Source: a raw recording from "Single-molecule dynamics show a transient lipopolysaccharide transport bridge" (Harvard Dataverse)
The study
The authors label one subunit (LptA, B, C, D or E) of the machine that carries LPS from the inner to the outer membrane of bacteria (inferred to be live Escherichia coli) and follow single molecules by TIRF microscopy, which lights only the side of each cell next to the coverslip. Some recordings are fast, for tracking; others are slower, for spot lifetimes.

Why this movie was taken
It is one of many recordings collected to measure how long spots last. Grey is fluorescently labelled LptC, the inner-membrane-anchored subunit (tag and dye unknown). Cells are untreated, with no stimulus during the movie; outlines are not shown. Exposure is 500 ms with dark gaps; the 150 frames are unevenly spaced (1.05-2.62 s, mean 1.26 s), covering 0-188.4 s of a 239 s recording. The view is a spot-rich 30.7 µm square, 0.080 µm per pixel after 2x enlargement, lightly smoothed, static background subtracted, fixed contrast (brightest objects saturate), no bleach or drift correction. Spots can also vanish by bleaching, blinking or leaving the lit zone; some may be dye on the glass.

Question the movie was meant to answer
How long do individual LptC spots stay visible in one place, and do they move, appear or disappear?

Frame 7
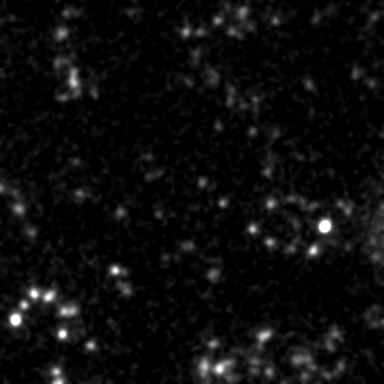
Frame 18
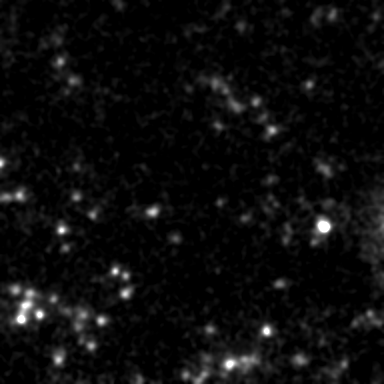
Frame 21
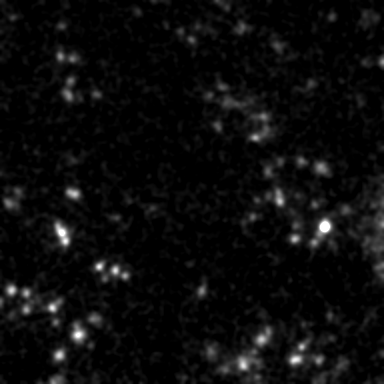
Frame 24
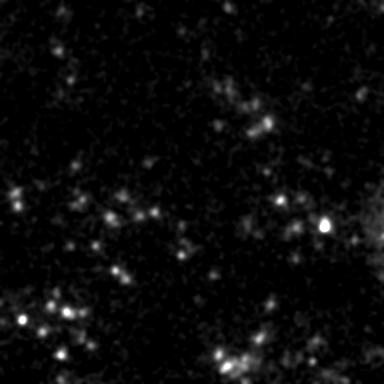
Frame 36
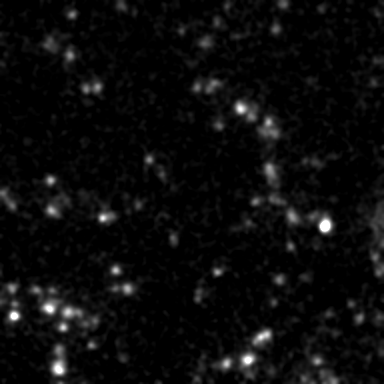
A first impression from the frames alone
A small patch hosts at least four successive or overlapping long LptC stays. Seen: besides the three holds in the summary (49-94, 81-188 and 123-185 s), a bright spot holds there at about 5-16 s. Spots lie close to that early position again at 101 and 107 s, before the 123 s arrival. Inference: repeated holding in one patch, while most LptC elsewhere exchanges, could mark a lasting group of outer-membrane LptD/E that recaptures LptC. A cell part pressed closest to the glass would give similar bias.

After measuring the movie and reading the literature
Four long LptC stays near one another
Four single LptC spots each stayed still for 12 to over 105 seconds at four different points within 1.7 micrometres of each other; no point held a spot for long twice, and whether the grouping beats chance depends on which stays are counted.

What cannot be tested comes first. The idea that a lasting group of outer-membrane LptD/E recaptures LptC needs a second colour, cell outlines or LptA depletion, and none is available. The one direct test possible here, re-use of the same point for a second long hold, failed at all 4 of 4 sites.

LptC sits in the inner membrane and joins a protein bridge that carries lipopolysaccharide outwards (established knowledge). Most spots here move or vanish quickly; a minority stop.

The observation is correct. Four spots hold still at 5-17 s, 49-94 s, about 80 s to the end of the excerpt, and 123-186 s, each fixed to about 40 nm and all within 1.66 µm. The spots at 101 and 107 s are brief visits. Drift and repeated frames are excluded, and smoothing or background subtraction could not produce such steps. The patch was, however, picked by eye from a crop chosen to be spot-rich.

Glass-bound dye is unlikely but not excluded. Off-cell stays are rare and dimmer. The first hold is followed by nearby dimmer spots in 4 of 4 frames, matched by 1 of 36 hold-free windows; the spots before the second hold are weaker evidence, matched by 6 of 37. Across all holds there was no such excess. The patch is not simply pressed closer to the glass, since short-lived spots there are of ordinary brightness and number.

Does the grouping beat chance? Counting all holds of at least 10 s, 4 are seen against 0.46 expected, but the field-wide scan gives p=0.20 (20 s or more: p=0.087). Counting every stay of 8 frames or more with a lenient tracker, the patch is unremarkable (p=0.96-1.0). Among bright stays it stands out: p=0.002 above amplitude 85 with the strict tracker, 0.024-0.030 with the lenient one, and it remains the top location over a range of cuts. These cuts were made after seeing the patch, and uneven brightness across the field was not modelled. One of three other LptC movies has a comparable group of three, borderline and possibly one site counted twice.

The best account (about 60%) is ordinary LptC holds on one or two neighbouring cells, grouped by chance or cell-to-cell variation. A real cell-sized excess of holding sites is possible (about 20%); its cause is untested.

The source paper could not be opened. The nearest opened paper, PMC11912417, already reports islands of LptD in the outer membrane. Only the grouping of these four LptC holds is left as new, in one patch of one movie.

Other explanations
1) A real local excess of LptD/E or engaged bridges over a cell-sized area: about 20%. For: the bright-stay scans. Against: 0 of 4 sites re-used for a long hold; not significant with all stays; no LptD/E channel. 2) Dye or label stuck to glass or debris: about 9%. Against: 3 off-cell stays of 8 frames or more in 493 µm² of background, amplitude 40-51 against about 100, scaling to about 0.02 in 3.1 µm² (inference). A is followed by dimmer spots 0.26 to about 0.9 µm away in 4 of 4 frames tested; 1 of 36 hold-free windows does as well. B is preceded by nearby spots in 4 of 4 frames, but 6 of 37 hold-free windows do as well, so B is weak evidence. D is the most exposed, with few mobile spots around it (0.14 per frame in 28 free frames, background median 0). 3) A cell part closest to the glass: about 8%. Against: short-lived spots there are not brighter (median 41 against 44, 90th percentile 78 against 91), and are of ordinary number (0.14-0.27 per frame against a cell median of 0.22). 4) One molecule hopping or blinking: about 3%. B overlaps C, and C overlaps D, so at least two molecules are needed. Bleaching cannot be separated from release for B and D.

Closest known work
Nearest opened: PMC11912417. LptD forms islands randomly distributed in the E. coli outer membrane by 3D-SIM, and OMPs and LPS are immobile. Same: an outer-membrane arrangement that could hold an inner-membrane partner in place. Different: no LptC, no single-molecule holds, no repeated capture. What is left as new is only the grouping of four long LptC holds in one patch, whose significance is unsettled. PMC5147803 (opened): TonB and FepA tracked singly in live E. coli, confined to sub-micrometre regions with apparent clustering; different proteins, no successive holds. PMC10842706 (source paper, not openable): by its title, a transient bridge seen by single-molecule dynamics. PMC13742822 and PMC12738788 (opened): P. aeruginosa Lpt structures; nothing on single molecules in cells at the words searched, and the first gave only an abstract-length text.

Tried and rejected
A count-only maximum-cluster test (p=0.49 for 10 s or more and 0.21 for 20 s or more) was set aside because crowded cells dominate it. The uniform-over-cells null in a check gave p=0.30 and 0.13. The short-density scan of a check (p=0.013 and 0.003) was replaced by a shadow-corrected one. In a check smaller and larger circles gave p=0.17-0.36 and 0.095-0.24 for all stays of 10 or 20 s or more, and bright-only p=0.010 and 0.003. The field-wide check for moving neighbours at hold starts and ends found none above baseline (0.39 and 0.38 against 0.44; the baseline includes the central area). In a check the "expected 0.00" is void because injections were kept away from long stays; only recall is used. My earlier claim that another bright cell near x262 y334 rivals the patch was tested in a check: it has 7 bright tracks against 1.43 expected (p=0.089 above 85), falling out once repeats at one place are merged, so that objection is withdrawn. The cell outline could not be resolved.

